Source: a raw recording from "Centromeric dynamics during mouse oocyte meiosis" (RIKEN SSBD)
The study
A collection of confocal time-lapses of mouse oocytes in meiosis, made to follow SUMO, PIAS ligases (which attach SUMO to proteins), Sgo2 and PP2A at centromeres, and centromeric cohesion.

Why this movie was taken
It is one of several recordings of oocytes expressing mEGFP-PIAS1; others in the set express PIAS1(dn), the dominant-negative C350S form. This one has the PIAS1 fusion without that mutation. Left panel: fluorescence, green mEGFP-PIAS1 and magenta H2B-mCherry (chromosomes), a maximum projection of 10 planes 2.7 µm apart, so depth is lost. Right panel: transmitted light, middle plane only. The field is 30 µm wide, 0.094 µm per pixel. There are 103 frames about 9.46 min apart, from 0 to 964.4 min; the stage at time 0 is not recorded and no stimulus is stated. Twelve frames are missing and black. Whole-field jumps are probably the microscope re-centring. Images are smoothed, gamma 0.8, with one fixed contrast per channel, so a weak channel may show mostly background; bleaching is uncorrected. The recording was not chosen for what it shows and may be uneventful.
Question the movie was meant to answer (inferred from the record): where is PIAS1 relative to the chromosomes over the recording, and does this change with time?

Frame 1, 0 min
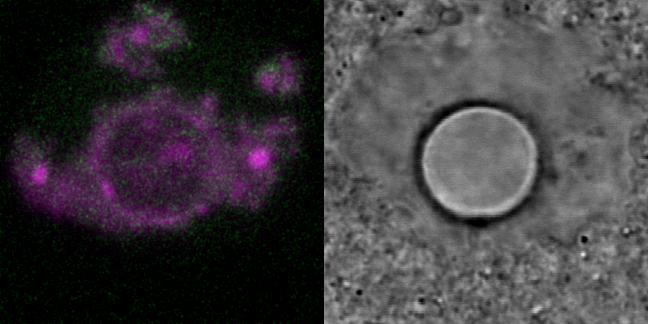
This is a fully grown mouse oocyte still arrested in prophase I, because its nucleus, the germinal vesicle, is intact: a smooth region nearly as wide as the 30 µm field sits within granular cytoplasm and holds one spherical nucleolus about 11 µm across. H2B-mCherry shows decondensed chromatin wrapped around that nucleolus as a ring, with other bivalent territories lying free in the nucleoplasm. The ring suggests the surrounded-nucleolus state, which in other work accompanies transcriptional silencing and competence to mature. The brightest H2B foci are probably chromocentres, where pericentromeric heterochromatin clusters.

When arrest is released, Cdk1 activation normally breaks down the envelope, chromosomes condense and a spindle assembles. Separase then cuts arm cohesin at anaphase I, while Sgo2–PP2A protects centromeric cohesin so sister chromatids stay paired until meiosis II. PIAS1 is a SUMO E3 ligase that could modify proteins in this pathway, so the movie asks where it resides as the chromosomes are remodelled.

At present mEGFP-PIAS1 is grainy but clearly chromatin-associated: it covers the perinucleolar ring and the free territories at well over ten times the cytoplasmic level, and is much weaker in nucleoplasm without chromatin. It coats the chromatin broadly and is only modestly higher at the brightest H2B foci, so no distinct centromeric foci stand out. Signal overlying the nucleolus may come from chromatin above or below it, because the planes are projected.

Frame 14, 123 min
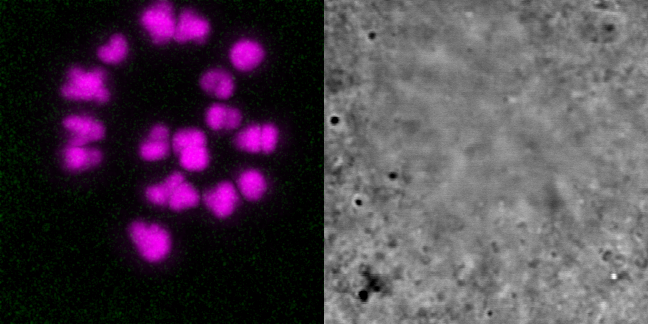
The oocyte has resumed meiosis and reached prometaphase I. The germinal vesicle still has an envelope and a full-sized nucleolus at 28 min but has lost both by 38 min, when only a nucleolar body about 3 µm across remains in the imaged plane; that too is gone by 57 min. This fast step is probably Cdk1-driven lamina and nucleolar disassembly. The chromatin ring gives way to a crowded mass of condensing chromosomes, which resolves by 85 min into compact, separate bivalents with much brighter H2B-mCherry, as packing concentrates the histone. By 104–123 min many bivalents lie on a loose ring with others inside. In other work, growing microtubules push bivalents outward into a prometaphase belt; that could be happening here, but the spindle is unlabelled.

PIAS1 leaves the chromatin before the nucleus visibly comes apart. The mEGFP-PIAS1 signal on chromatin falls about threefold between 19 and 28 min, while the nucleus still looks intact, and its enrichment is gone by 38 min. Release from chromatin as Cdk1 activity rises, leakage through an already loosened envelope, or degradation could start the loss; dilution into the large cytoplasm probably completes it. No centromeric foci are detectable afterwards, but weak binding could be hidden by noise and bright H2B.

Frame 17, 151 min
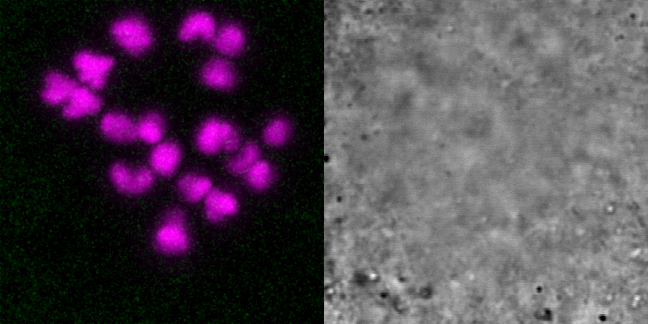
The oocyte is still in prometaphase I, with its bivalents being repositioned but not yet aligned. Over 28 min they shift by a few micrometres and change neighbours: those on one flank bunch into a tight cluster, while inner ones spread into irregular chains. The ring becomes less regular, so a prometaphase belt gains no support here. The group still spans about 23 µm, with no sign of a metaphase plate.

Probably microtubules are pulling on kinetochores whose attachments remain unstable. In other work, mouse oocytes take hours to build stable end-on attachments. Several bivalents stay two-lobed or bent into a V or U, consistent with homologues still joined by chiasmata, although projection can merge neighbours. The organelle-poor zone around them probably contains the forming spindle.

mEGFP-PIAS1 remains a faint grain without visible chromosomal or centromeric enrichment. The grain may be slightly sparser among the chromosomes than in outlying cytoplasm, but is too weak to establish exclusion.

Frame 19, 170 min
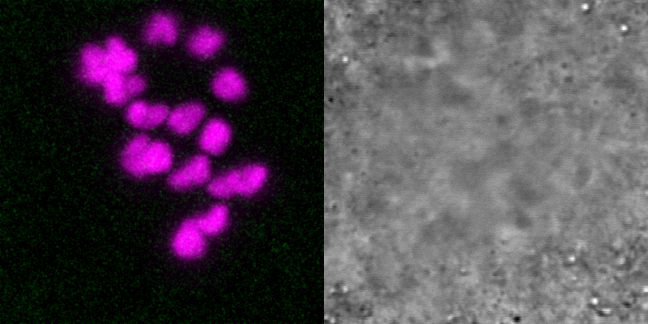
The oocyte is still in prometaphase I, but its bivalents are now gathering into a narrower group. The group's width falls steadily from about 23 to 20 to 18 µm while its length stays near 23 µm, mainly because bivalents on the flank opposite the tight cluster move inward. This could be an early step of congression, with microtubules and kinetochore motors drawing bivalents toward a future spindle equator. A turn of the chromosome group relative to the optical axis would also narrow it in projection, so I would not call it alignment yet.

The order remains loose: some bivalents still surround an open space, while others form staggered rows or overlapping pairs. Several change outline between frames, including a U-shaped one that appears to tilt or merge with a neighbour, consistent with reorientation while attachments remain unsettled.

mEGFP-PIAS1 remains faint grain, with no detectable recruitment to bivalents or centromeres as they move.

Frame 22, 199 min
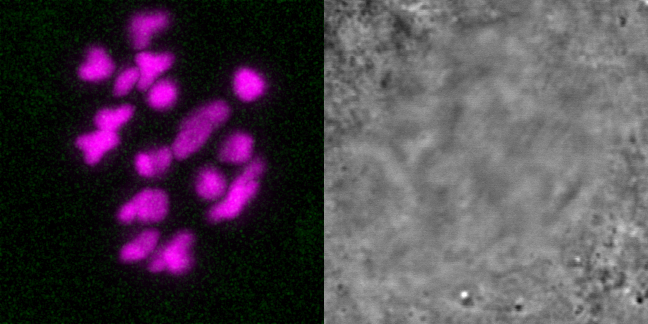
The oocyte remains in prometaphase I, and its bivalents are probably coming under tension from opposing microtubule attachments without yet congressing. Compact, rounded bodies increasingly give way to slender or tapered ones. By 199 min many share a similar oblique tilt, running across the group's long axis. One dim body is about 7 µm long, as expected if its chromatin were drawn out and less was stacked in depth. Bipolar pulling on homologues still linked by chiasmata could produce these shapes, and the common tilt may mark an emerging spindle axis. Rotation into side view, or two bivalents lying end to end, could also explain individual cases.

The narrowing noted at 170 min was not steady congression: the group tightens to about 14 µm at 180–189 min, then widens to 17–18 µm, while its length stays near 24 µm. Turning of the group or unstable attachments could cause this reversal.

The oocyte is also building up PIAS1 again: its cytoplasmic mEGFP-PIAS1, though still faint, has at least doubled since 123 min, probably through new synthesis. None of it is detectably concentrated on chromosomes or centromeres, even on the stretched bivalents.

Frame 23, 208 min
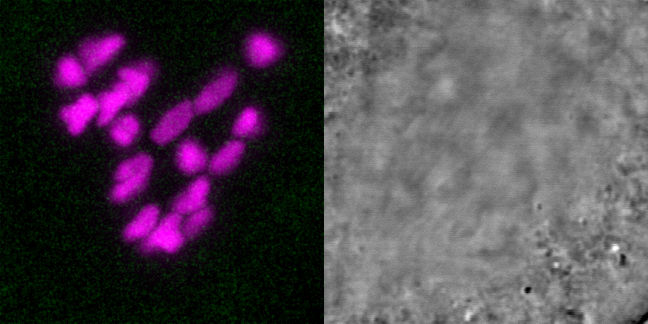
The oocyte is still in prometaphase I, and its bivalents are probably becoming bi-oriented on a common spindle axis before they congress. Most elongated bivalents now share nearly the same oblique tilt, across the tight cluster as well as the inner and lower groups, which strengthens the idea of opposing pulls along one axis. They remain scattered along that direction, with one rounded bivalent lying apart, so no plate has formed. A few rounded bodies may be end-on or not yet stretched. The group has shortened from about 24 to 21 µm and widened from 17–18 to 21 µm, which could reflect rearrangement or turning.

The dim 7 µm body was probably two overlapping bivalents rather than one drawn out, because two similarly dim bodies, each about 5.5 µm long, now lie end to end there. Homologue separation is unlikely without alignment or similar splitting elsewhere.

mEGFP-PIAS1 still shows no detectable enrichment on bivalents or centromeres.

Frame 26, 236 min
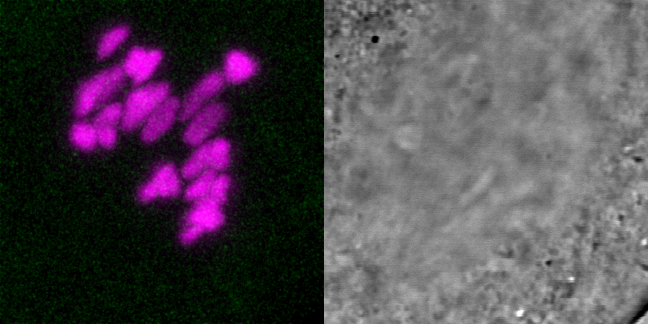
The bivalents are probably beginning to congress along the shared axis inferred at 208 min. Along the direction of their common tilt, the centres of the outermost bivalents draw in from about 19 to 15 µm apart, while the spread across it stays near 18 µm. The result is a rough, broken band across the tilt, with many bivalents side by side. Stragglers on one side probably account for much of the change: they lie apart at 227 min, but by 236 min similar bodies sit several micrometres closer in. The two dim, end-to-end bivalents slide into a parallel pair, supporting the two-bivalent reading.

Kinetochore motors and balanced microtubule pulling could drive this, although turning of the group could also contribute. A rounded bivalent still lies at the opposite edge, so this is late prometaphase I at most, with no compact plate.

mEGFP-PIAS1 still shows no detectable enrichment on bivalents or at centromeres.

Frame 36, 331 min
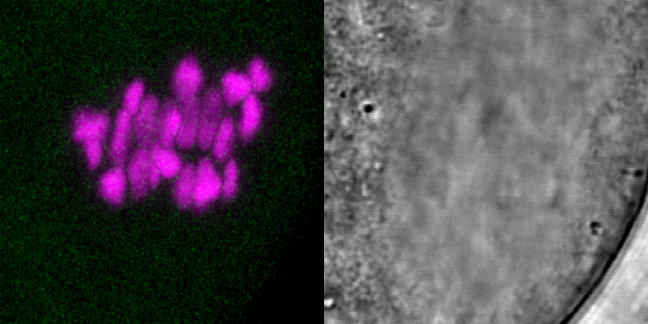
The bivalents are congressing further, but the oocyte is still in prometaphase I without a compact plate. Along their shared tilt, their centres narrow from about 15 to 9–10 µm by 284 min, mostly after 265 min as the stragglers join the band. They then loosen to 11–13 µm and form two staggered tiers by 331 min. Attachments are probably still being adjusted. The tiers are unlikely to be separated homologues, since I count roughly 20 bodies, matching the mouse's 20 bivalents, and many remain slender.

The shared tilt turns about 35° overall, with small reversals before 293 min and most of the turn after it. Bivalents turning together suggests one spindle holds them, though the whole oocyte could be rolling. The cortex also lies nearer, about 15 µm rather than 20 µm away, but rolling prevents calling this spindle migration.

The cytoplasmic PIAS1 pool keeps growing: mEGFP-PIAS1 beside the chromosomes rises by more than half over this interval, to about five times its level at 123 min, and stops at the oocyte's edge. Such growth points to accumulating fusion protein rather than autofluorescence, although a shallower position could add to it. Bivalents show no PIAS1 foci, and any excess over them is still too slight to separate from bleed-through of the bright H2B.

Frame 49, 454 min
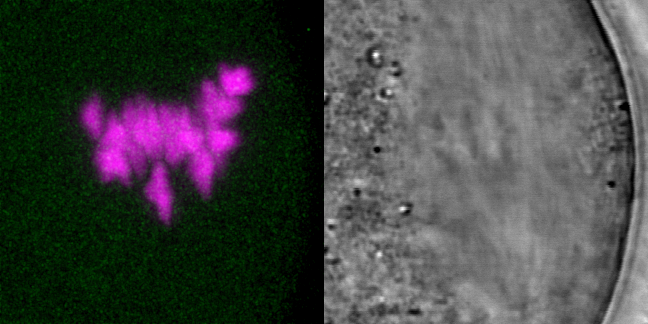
The bivalents are building a metaphase plate but not holding it, so the oocyte is probably still in late prometaphase I. The two tiers merge into one band by 350 min. At 369 min bivalents lie off both of its faces, and by 416 min nearly all are side by side, with centres within about 7 µm along the spindle axis. One bivalent then sits apart at 435 min. By 454 min a similar body is nearer the band, while another projects from the opposite face and others trail from one end.

This pattern suggests that individual attachments detach or become unbalanced and are then corrected. Anaphase is unlikely, because the strays are single and the central mass has not split. Faint streaks parallel to the bivalents in the organelle-poor zone probably reflect spindle fibres, lying roughly along the nearby cortex. That cortex is about 13 µm from the group's centre, too small a change to show migration.

PIAS1 is now weakly but detectably concentrated on the meiosis I bivalents. From about 407 min mEGFP-PIAS1 forms a diffuse haze over the band, reaching about 1.4 times the surrounding cytoplasm by 454 min. H2B brightness has not changed, so bleed-through alone cannot explain the growing excess; the rising cytoplasmic pool probably drives more binding. No centromeric foci are resolved within it.

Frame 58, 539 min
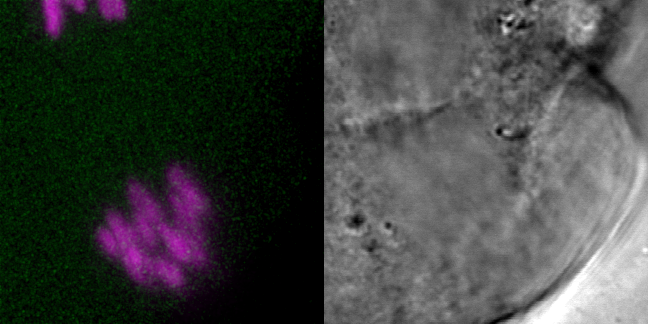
The oocyte has entered anaphase I and is now beginning cytokinesis. The bivalents spread unevenly again at 482–492 min, then regroup into a tilted band by 511 min. By 529 min they have split along the spindle axis into two sets about 13 µm apart, with a few bodies trailing between them. Near-simultaneous separation after hours of adjustment probably reflects checkpoint release, APC/C activation and separase cutting arm cohesin.

Several separated chromosomes appear as close parallel rods at 529 min, as expected if sister arms have come apart while protected centromeric cohesin still pairs them; the centromeres themselves are unlabelled.

By 539 min the sets are at least 20 µm apart, with no chromatin visible between them. A notch and inward folds in the cortex mark furrowing around a broad lobe holding one set. This lobe may become the polar body, but its fate is unsettled. That set's dimmer H2B-mCherry probably reflects depth.

PIAS1 stays weakly on the chromosomes through their separation. The mEGFP-PIAS1 haze reaches about 1.5 times the surrounding cytoplasm on the bivalents by 511 min and is still visible over both sets at 529 min and over the lobe's set at 539 min, without resolved centromeric foci. None gathers in the region between the sets.

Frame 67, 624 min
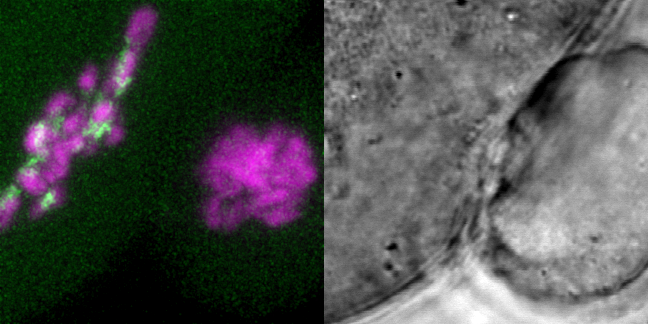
The oocyte has extruded its first polar body and is probably in prometaphase II, with PIAS1 now concentrated on the chromosomes it kept. The earlier lobe pinches off around its chromosome set, settling its fate. The retained set packs into a compact mass by 567 min, with no visible nucleus, then separates into individual bodies at 596–605 min. By 624 min these extend in a loose array at least 24 µm long beside the polar body, perhaps along a forming meiosis II spindle.

PIAS1 loads in two steps. First the diffuse coat on the retained set strengthens, from about 1.8 times the surrounding mEGFP-PIAS1 at 548 min to 2.3 times at 577 min. Then foci emerge at 577–586 min, first at one end of the mass, become many by 596–605 min, when they peak, and turn into irregular patches on and between chromosomes by 624 min. Pericentromeric binding is plausible, because the PIAS SAP domain can bind A/T-rich DNA (PMC10999569), but no centromere marker confirms it. The fall in Cdk1 activity at meiosis I exit could permit loading, and the growing cytoplasmic pool probably adds to it.

Polar-body chromatin carries a similar weak coat at 548 min but gains no foci: at 624 min, with H2B about as bright as on the retained set, its PIAS1 signal is less than half as strong. A faint PIAS1 patch at the constriction from about 558 to 615 min, not seen at 624 min, probably marks the midbody.

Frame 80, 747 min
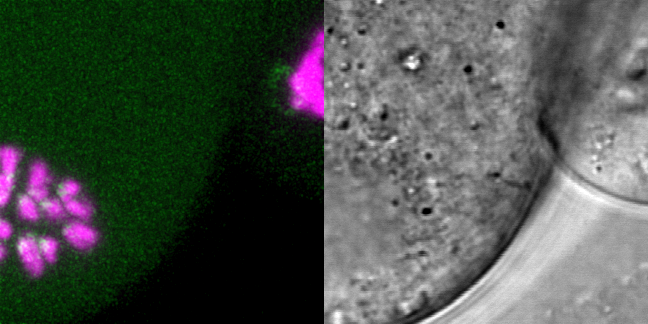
The oocyte is probably advancing through prometaphase II, and PIAS1 first comes off the chromosomes it kept and then starts to return. mEGFP-PIAS1 foci cover about a quarter of the chromatin at 624 min but under a tenth by 643 min and almost none at 700 min. From 709 min they reappear, and by 747 min many distinct foci are back, several near one end of a rod. H2B dims at 643–700 min too, so the set probably sits deeper and some signal is lost that way, but PIAS1 falls much more than H2B. A changing cell-cycle state, with the still-rising cytoplasmic pool feeding the return, could explain this, though nothing here reports Cdk1. Mouse centromeres lie near one chromosome end, so pericentromeric binding is plausible, but H2B overlap limits the reading.

The long array seen at 624 min breaks up by 643 min, so it was not a stable spindle arrangement. By 709–747 min many chromosomes are distinct rods or ovals, several side by side, next to an organelle-poor zone that may hold a spindle. Part of the set is out of view, so a plate cannot be judged.

Polar-body chromatin goes from bumpy, with separate projections, to dense and smooth, consistent with compaction. Beside it, facing the oocyte, a faint PIAS1 spot from 690 min becomes a hollow, ring-like mesh about 4–5 µm across by 737–747 min. It is probably a midbody remnant kept by the polar body, though an aggregate is possible.

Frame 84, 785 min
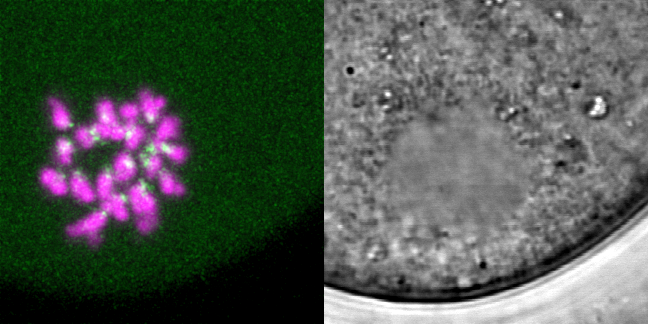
The oocyte is still in prometaphase II, and the chromosomes it kept are probably spread around a forming spindle rather than aligned. With the whole set in view at 785 min, I count roughly 20 separate bodies, as expected for 20 sister-chromatid pairs. They form a loose rosette about 14 µm across with a gap inside it, over a round organelle-poor zone of similar size. This could be a spindle viewed near its axis, although a disordered set would also rule out a plate.

PIAS1 goes on building up on the chromosomes after its low point near 700 min. mEGFP-PIAS1 foci are numerous by 756–785 min and a little stronger than at 747 min, with H2B brightness almost unchanged, so this is not only the set moving into focus. By 785 min several foci sit at one tip of a rod, often facing the interior. That strengthens the pericentromeric reading: in mouse, terminal centromeres would point toward the spindle with arms outward. Some foci lie between chromosomes, so projection or non-chromosomal aggregates remain possible.

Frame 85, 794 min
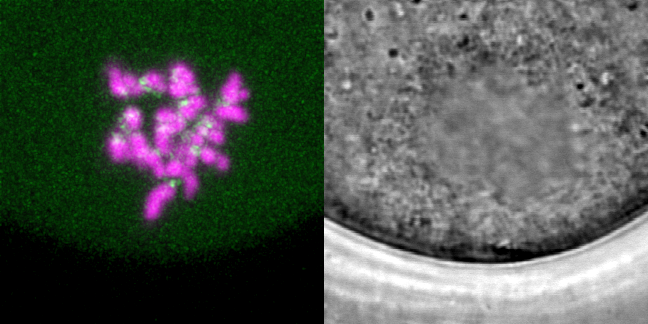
The oocyte is still in prometaphase II, with its chromosomes being repositioned but not aligned. Within one frame the loose rosette loses its regularity: neighbours crowd into short chains and overlapping clusters, while the group still spans about 13–15 µm and the organelle-poor zone persists around it. Unstable kinetochore–microtubule attachments are a likely cause, although tilting of the whole set would also reshape its projection. The loss of the rosette weakens the idea of a stable spindle seen near its axis.

PIAS1 stays with the set through this rearrangement, with no clear further loss. A rod lying apart at the edge keeps an mEGFP-PIAS1 focus at its inward tip, probably the same rod as at 785 min, which favours attachment near one chromosome end, perhaps pericentromeric. Other foci lie between chromosomes, including a thin streak about 2 µm long along the gap, so PIAS1 may also form material linking neighbouring ends or lying off the chromatin; projection cannot separate these.

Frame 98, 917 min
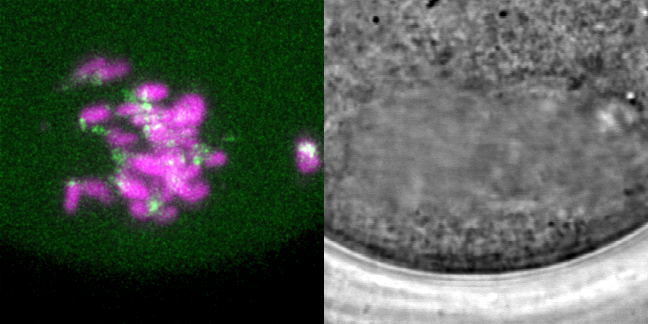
The oocyte is in late prometaphase II, with a bipolar spindle probably now in side view and its chromosomes congressing without holding a plate. The organelle-poor zone lengthens from about 14 to 28 µm along the cortex but stays about 12 µm wide. Spindle elongation or turning into side view could do this, so the near-axis view proposed at 785 min is plausible again. The chromosomes become parallel rods by 851 min and a band about 7 µm deep by 879 min, with strays on both sides. By 917 min the band is looser, and one body lies about 13 µm away, near the zone's end. Unbalanced attachments could explain this, as could premature sister separation; the scattered, single strays argue against anaphase II.

mEGFP-PIAS1 foci are brighter and more compact than at 794 min. At 879 min strays on both sides carry PIAS1 at their pole-facing tips, as expected if terminal mouse centromeres lead poleward; this strengthens the pericentromeric reading. Streaks beyond these tips may be stretched pericentromeric chromatin, but isolated PIAS1 patches also remain.

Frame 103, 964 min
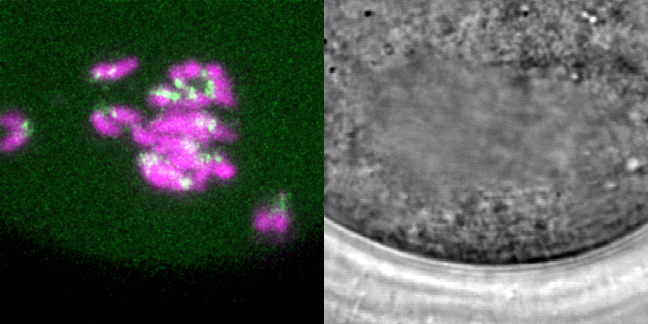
The recording ends with the oocyte still in late prometaphase II. Its spindle has not gathered every chromosome into a plate. The central band holds most of them, about 9 µm deep and 12 µm across, but strays persist on both sides. One V-shaped body moves steadily outward, from about 8 to 16 µm from the group's centre, while the stray on the other side stays 11–13 µm away. Attachment to only one pole, with uncorrected errors, would explain this; single strays still argue against anaphase II.

The strays show what PIAS1 marks. Several are two rods forming a V, with mEGFP-PIAS1 at or just beyond the vertex, as expected of terminal-centromere sister chromatids still joined there. This strengthens the pericentromeric reading and weakens the premature separation suggested at 917 min, as that stray now looks paired too. The outermost vertices face inward, so these pairs may lie near or beyond a pole with arms trailing outward.

Overall, meiosis I bivalents carried only a weak, diffuse PIAS1 coat, seen from about 407 min. Foci formed at meiosis I exit, nearly vanished around 700 min, then returned, and now cover about as much chromatin as at their first peak at 605 min.

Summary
This oocyte completes meiosis I and halts its visible progress in meiosis II, still rearranging chromosomes. It begins in prophase I arrest with an intact nucleus. The envelope breaks down between 28 and 38 min, probably through Cdk1 activation, and separate bivalents are clear by 85 min. For hours the bivalents reposition, take up a shared tilt (about 208 min) and gather into bands that repeatedly lose members (350–492 min), as expected while kinetochore attachments are corrected.

Anaphase I is under way by 529 min, probably driven by separase cutting arm cohesin. The cortex is furrowing by 539 min, and a polar body then pinches off. The retained set packs together by 567 min without a visible nucleus and resolves into individual bodies by 596–605 min. These chromosomes form a loose rosette at 785 min and a rough band at 879 min. At 964 min several strays remain, so the oocyte is probably in late prometaphase II. V-shaped pairs suggest that sister chromatids remain joined near their centromeres, where cohesin is normally protected.

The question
PIAS1 is on chromatin for much of the recording, but its amount and pattern change with stage. mEGFP-PIAS1 coats prophase chromatin at well over ten times the cytoplasmic level (0–19 min), falls about threefold by 28 min while the nucleus still looks intact, and is gone by 38 min. The cytoplasmic pool then rises steadily from about 100 min. A weak, diffuse coat appears on meiosis I bivalents, about 1.4 times the cytoplasm by 454 min, and stays through anaphase I. On the retained set it strengthens from 548 min, foci emerge at 577–586 min and peak at 605 min, nearly vanish by 700 min, then return and reach a similar level by 964 min. Foci at rod tips and V vertices (785, 879, 964 min) suggest pericentromeric binding.

These changes are clear; their cause and exact site are not. Rising expression helps reveal later binding, and a deeper position exaggerates the low point. No centromere marker is present. Two other PIAS1 oocytes that divided show the meiosis I coat and the peak, dip and return, so this is not peculiar to one cell. Two PIAS1(C350S) oocytes show no chromosomal enrichment in either division, which suggests that binding needs an intact ligase domain.

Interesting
1. Retained chromosomes gain PIAS1 foci after anaphase I, but polar-body chromatin does not, although both sets carry a similar weak coat at 548 min and similar H2B brightness at 624 min. Loading may need factors or a cell-cycle state that the polar body lacks. I am fairly sure of the difference, less of its cause. Staining endogenous PIAS1 in both sets, with a Cdk1 activity reporter, would test this.

2. PIAS1 foci come in two waves, at meiosis I exit and again in meiosis II, with a low point near 700 min. The first may follow a brief fall in Cdk1 activity and the second the growing pool; both are guesses. One PIAS1 oocyte that showed no division in the frames sampled also built a strong diffuse coat, so leaving meiosis I is not needed for binding as such. Imaging with a Cdk1 reporter, with translation blocked after anaphase I, would separate these.

3. Some PIAS1 lies beyond chromosome tips or between chromosomes (794, 879, 964 min). It could mark stretched pericentromeric chromatin, links between neighbours, or overexpression aggregates. Confidence is low because of projection. Super-resolution imaging with CREST and major-satellite FISH, plus a lower dose, could separate these.

4. Paired chromosomes remain unaligned more than seven hours after anaphase I. Another PIAS1 oocyte and both PIAS1(C350S) oocytes form a meiosis II plate, so PIAS1 expression alone does not explain the strays. Attachment or congression may be faulty in this cell, or recording may have delayed it. Scoring alignment in more oocytes, with uninjected and mEGFP-only controls and cold-stable kinetochore fibres, would help.

